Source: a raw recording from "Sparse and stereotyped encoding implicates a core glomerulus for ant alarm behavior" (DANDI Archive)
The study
The authors image odour-evoked calcium signals in the antennal lobe, the brain's first smell centre, of living clonal raider ants (Ooceraea biroi). They ask how alarm pheromones are represented across its glomeruli and how alike this is between individuals. The collection covers several ants given alarm pheromones, general odorants or paraffin oil.

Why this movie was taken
It is a negative control, paraffin oil alone, given from 2.3 to 7.3 s. The ant is a transgenic clonal line B worker, 97-104 days into adulthood, with GCaMP6s in olfactory sensory neurons (ObirOrco-QF2, 15xQUAS-GCaMP6s); GCaMP6s brightens as calcium rises. Right antennal lobe, two-photon; up is lateral and right anterior, though the picture may be rotated or mirrored. Left panel: fluorescence, dim planes brightened. Right panel: largest rise over the first two volumes among the planes, black 0% or less to white +150%; falls are not shown. There are 40 volumes, about 1.2 s apart, from 0 to 47.18 s; each panel is about 148 µm wide (0.385 µm per pixel). Each frame is a maximum projection of 8 of 33 planes, 15 µm apart, 35-140 µm deep, so depth is lost. Sideways shifts were cancelled; depth drift and bleaching were not. Movement or drift can cause speckle, patches or bright edges in the right panel.

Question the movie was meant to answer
Does fluorescence in the antennal lobe change during or after paraffin oil alone, and if so where and when?

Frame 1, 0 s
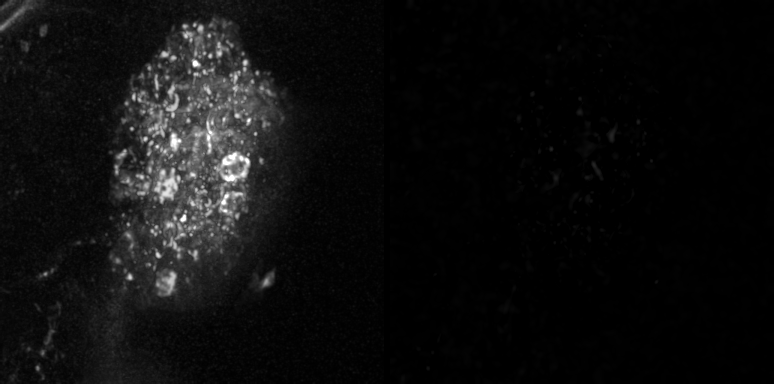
The antennal lobe is at rest before the stimulus, and what glows in it is the incoming axons of olfactory sensory neurons. Their cell bodies lie in the antenna, where odorant receptors paired with the co-receptor Orco form ion channels. In insects, odour binding opens these channels, spikes travel to the lobe, and calcium enters the axon terminals as they release transmitter. Axons carrying the same receptor generally converge on one glomerulus, so an odour normally appears as a particular set of brightening glomeruli; clonal raider ants have about 500.

GCaMP6s already outlines an oval lobe packed with bright puncta, short fibres and a few rings roughly 10 µm across. The puncta are probably axonal swellings or accumulated indicator, and the rings perhaps terminals lining small glomeruli. This resting brightness reflects indicator amount as well as calcium, so brighter spots need not be more active. The rise map is nearly black, with only faint flecks and no whole glomerulus lit, but this volume is part of its own baseline, so a small value is expected.

Paraffin oil, the odour solvent, will test whether the oil, the puff's airflow or a contaminant excites these neurons by itself.

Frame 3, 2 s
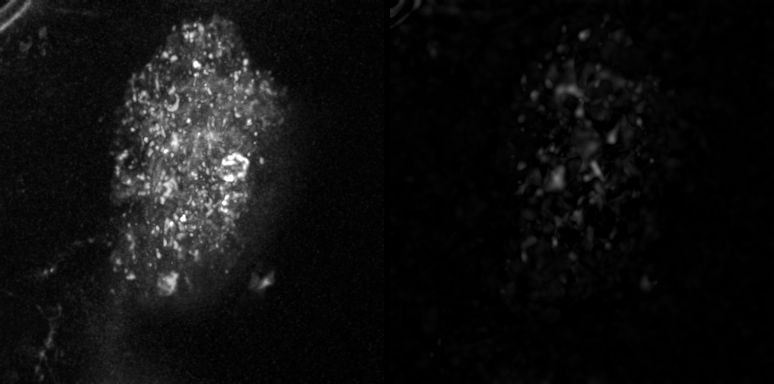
The antennal lobe has probably shifted in depth just as paraffin oil arrives, so a different slice of its axon terminals is being sampled. This volume falls about 0.1 s after stimulus onset, and weak rises are now scattered through the lobe as specks, a short rod, an arc and a few compact patches. At the same time the resting anatomy changes: the curved fibre at the lobe's centre drops from view, a rosette of puncta breaks up, and the large ring alters its outline. Calcium can brighten or dim a terminal but would not redraw it this way. Faint arcs also appear along the bright lines outside the lobe, which fits movement.

The ant may have flinched at the airflow, or haemolymph pumping or muscle contraction may have nudged the brain; the movie cannot say which. The compact patches could hide a small calcium rise in some glomeruli, but no glomerulus stands out clearly. This is also the first volume outside the baseline.

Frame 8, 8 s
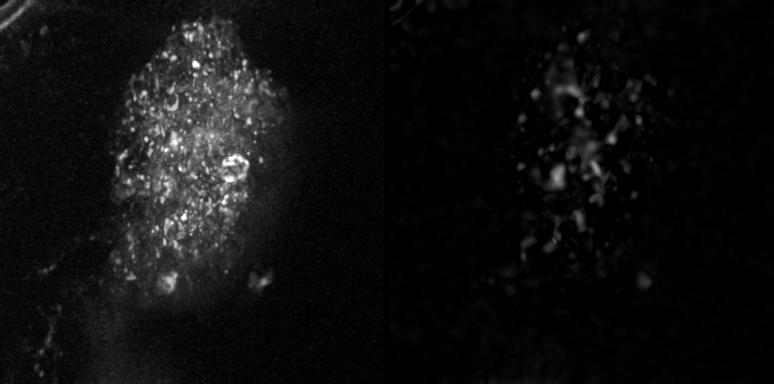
The antennal lobe shows no clear odour-type response during the oil. The rises seen at stimulus onset strengthen until about 5 s, then ease by roughly a third across the lobe in the same places. The strongest is a compact patch roughly 10 µm long in the middle of the lobe, which reaches about +50% and falls to about +40%, with an arc, a rod and scattered specks around it. This last volume comes about 1 s after the oil ended, and most of these rises remain, though a faint band near one edge has weakened.

A change of depth that has lasted since 2 s probably explains most of this, because the large ring of terminals becomes thinner and partly open, and a small bright body outside the lobe changes shape as its edge registers a rise. The compact patch lies where the rosette of puncta broke up. It is glomerulus-sized, so calcium entry into one set of terminals, perhaps evoked by airflow or a contaminant, remains possible. Persistence just after offset cannot separate the two: in this ant's alarm-pheromone recordings, glomeruli stay lit long after the odour ends. A rebuilt rosette as the patch fades would favour displacement.

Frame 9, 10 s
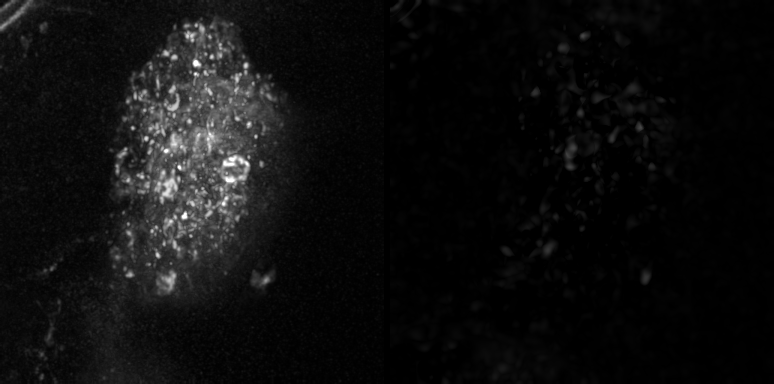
The antennal lobe has probably slipped back, at least partly, toward its starting depth about 2 s after the oil ended. The rosette of puncta that broke up at 2 s is whole again, almost as it was at 0 s, and at that same site the compact patch, the strongest rise at 8 s, has dropped to baseline. Most other rises fade with it in this one volume, leaving a weaker crescent about 10 µm away beside a faint disc. The return is incomplete, because the large ring of terminals looks rounder but does not regain its starting outline, and the two-winged body outside the lobe keeps a weaker rise along its edge.

Falling calcium would dim terminals in place. GCaMP6s could decay this much in about two seconds, but it would not rebuild a rosette. The patch's rise therefore probably depended mostly on where the tissue lay. The crescent and disc are glomerulus-sized, so a small late calcium rise remains possible, but nothing here resembles a clear odour response.

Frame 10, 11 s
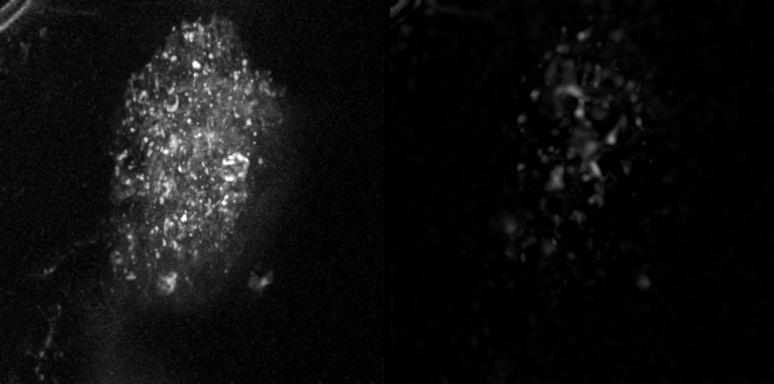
The antennal lobe has probably moved back to roughly the depth it held from 2 to 8 s, about 4 s after the oil ended. Within this single volume the rosette of puncta breaks up again, and rises return to the places they held at 8 s: the arc with a knob below it, the oblique rod and the compact patch, which is weaker than before (about +23% against +39%). The change at 10 s was therefore a brief excursion. Faint rises also strengthen again along the bright lines outside the lobe, which a calcium response in the terminals would not explain.

Calcium would have to vanish and return at the same sites in about 2.4 s while the terminals' outlines changed and changed back in step. A short shift of the brain, perhaps from a muscle contraction or haemolymph pulse, is simpler. Lateness alone does not exclude a response, because glomeruli in this ant's alarm-pheromone recordings begin to brighten between about 1 and 6 s after the valve opens. Those glomeruli grow over several volumes, however, whereas this whole pattern switches off and on.

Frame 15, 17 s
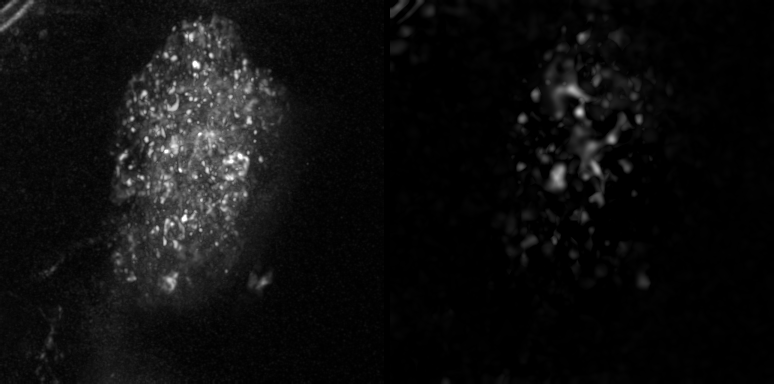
The antennal lobe has largely stayed in the slice of axon terminals it returned to at 11 s, and it still shows no clear odour-type response. The same arc, knob, oblique rod and compact patch keep their places and strengthen until about 15 s, roughly 7 s after the oil ended, with the knob about doubling. They then level off or fade slightly, while a diffuse glow at the lobe's edge disappears. The large ring and the remains of the rosette lose a little more of their starting outline.

A slow drift in depth probably explains this best, because rises also grow along the bright lines outside the lobe, where there are no terminals to respond. The slow climb alone does not rule out calcium: in this ant's recording with the alarm pheromone 4-methyl-3-heptanone, the strongest glomerulus climbs until 10 to 11 s and stays raised for many seconds. The two glomeruli that respond most strongly there reach about +70% and +100%, but their matching sites here stay at or below about +20%, so alarm pheromone carried over in the air line is not apparent.

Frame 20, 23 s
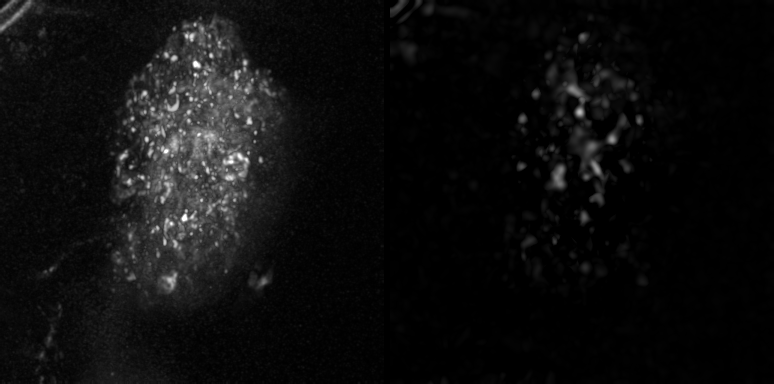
The antennal lobe stays nearly steady and still shows no clear odour-type response almost 16 s after the oil ended. The arc, knob, rod and compact patches keep their positions. They waver together from volume to volume and end slightly weaker overall, with the arc's side limb and the compact patch fading most, and no new glomerulus lights up. The axon terminals hold nearly the same outlines, although the large ring recovers a little of its earlier shape, so any remaining movement is small.

Persistence alone does not identify the cause. Odour-evoked GCaMP6s signals in this ant's alarm-pheromone recordings last tens of seconds after the valve closes, through continued firing, lingering odour or slow calcium clearance. Tissue resting at a different depth from the baseline needs no such activity, and faint rises along the bright lines outside the lobe persist too. Distant sites also dip and recover in the same volumes, which fits small movements of the whole lobe better than separate olfactory neurons. Slow drift or bleaching could account for the slight weakening.

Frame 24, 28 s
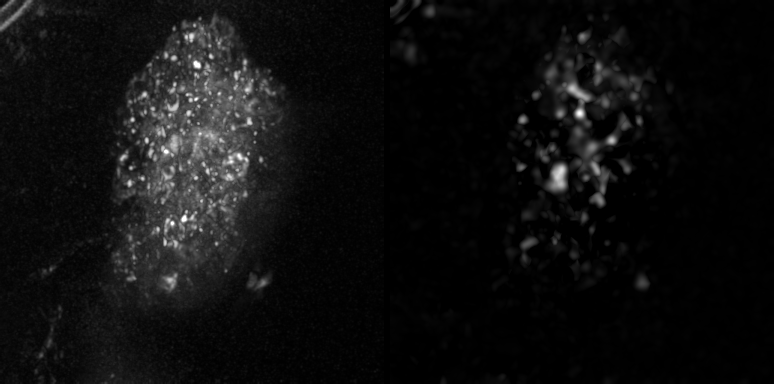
The antennal lobe probably slips again in depth at about 24 s, because rises strengthen across it within a single volume, almost 17 s after the oil ended and without any new stimulus. The compact patch nearly doubles in that step, from about +32% to +58%, then climbs more slowly to about +71% by 28 s and becomes the strongest site. At the same moment a small ring of terminals, about 5 µm across, comes into view at the patch's own position, where only the remnant of the rosette had been. The arc and knob recover, more specks appear in the lower lobe, and the two-winged body outside the lobe begins to brighten along one wing. Inside, the large ring loosens.

The new ring means that the patch samples different terminals from before, so its rise need not report calcium. Spontaneous firing of one set of olfactory neurons could still add to its brightness. A solvent response starting this late is unlikely. The renewed rise also means bleaching alone cannot explain the weakening at 23 s.

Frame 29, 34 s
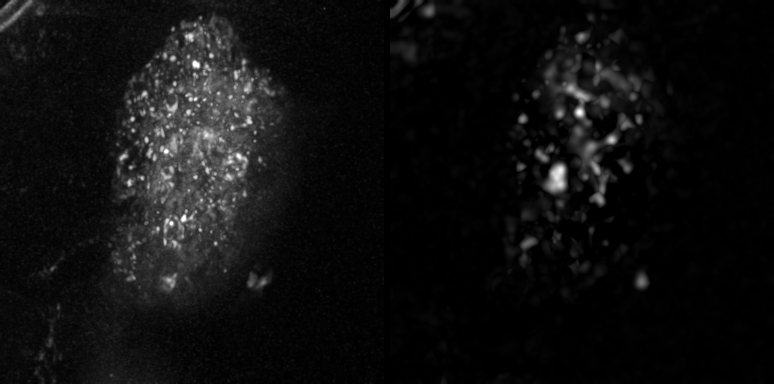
The antennal lobe changes only slowly now, and its olfactory axon terminals show no new stimulus-linked response almost 27 s after the oil ended. The compact patch remains the strongest rise and, through some wavering, edges up from about +71% to +87%. The arc, knob and rod keep their places, and a faint, diffuse band near the upper edge of the lobe wavers and ends slightly stronger. The clearest change lies outside the lobe: the two-winged body's rise roughly doubles by 31 s as one wing brightens, then eases slightly.

The body lies outside the lobe, so its change points to tissue still sliding through the imaged planes rather than to an odour response. The resting outlines of the terminals also keep drifting slightly away from their starting form, while the small ring at the patch's site stays in view. Small pulsations of the brain could cause the wavering, although sampling every 1.2 s is too sparse to show a rhythm. Tonic firing in the patch's olfactory neurons remains possible, but nothing ties it to the oil.

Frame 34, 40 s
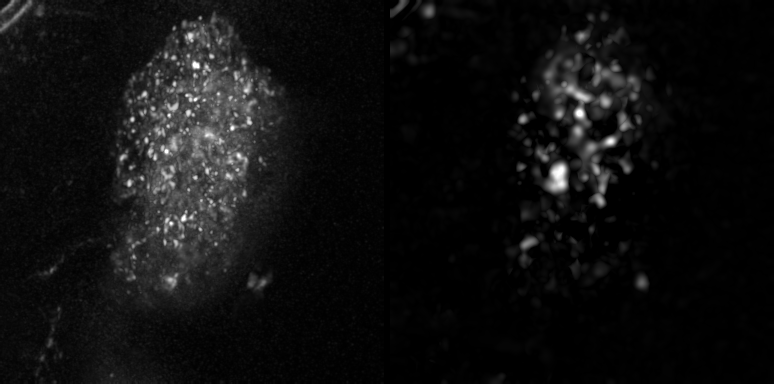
The antennal lobe probably continues a slow, slight drift in depth, and its axon terminals show no new odour-type response almost 33 s after the oil ended. Modest rises build through the probably lateral part of the lobe, mostly by 39 s and at established sites. A small rounded spot beside the arc's oblique limb gains most clearly, from about +46% to +70%, while the compact patch stays strongest and grows a little more, to about +99%. Over the same seconds, the large ring of terminals loses more of its brightness and definition.

Some structures strengthening while another fades is what a small shift of the sampled slice would produce, and bleaching alone could not cause the gains. Spontaneous firing of a few olfactory neurons could brighten the rounded spot too, since it holds its place. The two-winged body outside the lobe keeps its shape while its rise eases slightly, so any movement is small.

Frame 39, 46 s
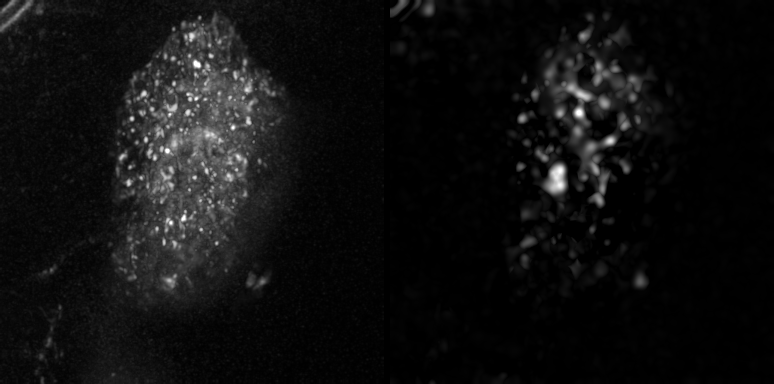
The antennal lobe nears the end of the recording, almost 39 s after the oil stopped, with no clear odour-type response in its olfactory axon terminals. Rises at established sites peak between 41 and 44 s and then fall back by about a tenth. The compact patch reaches at least +115% at 41 s, where its brightest part reaches the map's ceiling, and drops to about +95% by 46 s; the elongated patch in the lower lobe fades most steadily. No new glomerulus lights up. The resting outlines of the terminals also shift slightly back toward their starting form as the rises fall, which fits a small reversal of the depth drift.

Across the movie, fluorescence did change during and after the oil. The rises, however, switched off and on with redrawn anatomy at 10 and 11 s, stepped up at 24 s as a new ring of terminals came into view, and appeared outside the lobe too. Displacement explains most of this better than solvent-evoked firing. A small response at onset, or spontaneous activity in the compact patch, remains possible; following single glomeruli in the unprojected planes would test both.

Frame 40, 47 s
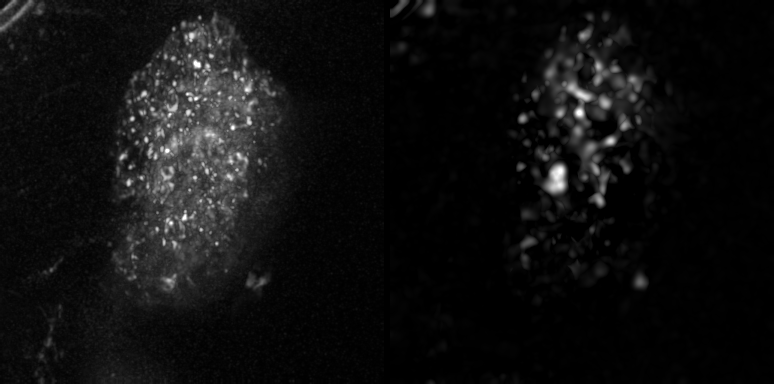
The olfactory axon terminals are essentially unchanged in this last volume, almost 40 s after the oil ended. The established rises and resting outlines keep their places, and the compact patch stays at about +96%, so the fall since 41 s has paused rather than reversed. A faint, diffuse patch beside the knob strengthens again, but it has come and gone there over the preceding volumes, and one volume cannot be told from that wavering.

The body outside the lobe also keeps its rise, which still fits tissue resting at a different depth from its baseline. No set of glomeruli switched on during the oil and then faded smoothly in place, apart from changes in the anatomy. The only volume in which the compact patch returned to baseline was the one in which the rosette returned too. The movie therefore gives no clear evidence that paraffin oil excites these neurons, though weak or brief calcium signals hidden by the displacement remain possible.

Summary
Olfactory sensory neurons carry odour information from the antenna into the antennal lobe. An odour should make a set of glomeruli brighten in place as calcium enters their axon terminals. At 0 s, GCaMP6s outlined puncta, fibres and ring-like terminals at rest.

At about 2 s, just after oil onset, scattered rises appeared while the resting anatomy was redrawn, including a compact patch where a rosette of puncta broke up. They strengthened until about 5 s and eased by 8 s. At 10 s, for about one volume, the rosette returned and the patch vanished. By 11 s the rosette had broken up again and the rises were back at their earlier sites. They grew until about 15 s, weakened slightly by 23 s and stepped up at 24 s, when a small ring of terminals came into view at the patch. The patch then dominated, peaked near 41 s and stayed bright to 47 s. The large ring lost definition, and the projected terminals dimmed by about 13%, mostly before 24 s.

Depth displacement, partly in abrupt steps and partly as slow drift, probably explains most of this, with bleaching perhaps adding to the dimming.

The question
Fluorescence did change during and after the oil, but the movie answers only partly whether calcium changed. Rises appeared across the lobe at 2–8 s, nearly vanished at 10 s, and then held mostly fixed sites from 11 to 47 s, strongest in the compact patch. The frames at 0, 8, 10 and 11 s show anatomy and rises switching together, and those at 23 and 24 s show a second redrawing. Rises outside the lobe point the same way. Their long duration is not evidence either way, because glomeruli in this ant's alarm-pheromone recordings also stay lit for tens of seconds. Those glomeruli, however, stand out singly, begin about 1 to 6 s after the valve opens and change smoothly. The two strongest sites for 4-methyl-3-heptanone show no comparable response here. There is no clear paraffin-oil response, but displacement could still hide a weak or brief one. Another ant given paraffin oil also shows widespread rises as its anatomy is redrawn, and they nearly disappear when it returns, so such shifts are not peculiar to this trial. In a sister study, trials with obvious motion artefacts were excluded (PMC11265976).

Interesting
1. The compact patch behaves like tissue moving between planes. It appeared as the rosette broke up, vanished when the rosette returned at 10 s, and jumped when a new ring about 5 µm across came into view there at 24 s. A similar patch appears at 2 to 4 s in this ant's 4-methyl-3-heptanone recording and is gone by 6 s, as the pheromone glomeruli light up. I am fairly confident in movement, although late spontaneous firing could add to it. Tracking this site plane by plane, with a calcium-independent fluorophore, would separate them.

2. Rings about 10 µm across suggest that olfactory axons line the rim of some glomeruli and leave the core to other neurons. My confidence is low to moderate, because projection could create or distort rings. High-resolution stacks with synaptic and projection-neuron labels would test it.

3. The first redrawing came just after oil onset, and a similar one occurs at the same time in the 4-methyl-3-heptanone recording, so this ant may react to the valve or the change in airflow. Honey bee glomeruli do respond to clean air pulses (PMC8691435), but in the sister study's set-up stimulus air already flowed and was only redirected through a vial (PMC11265976). Settling at the start of a recording would look the same. My confidence is low, because similar shifts came later and another ant shifted at 6 s. Repeated air-only and no-puff trials, with valve times varied and muscle recording or body video, would show whether movement follows the puff.

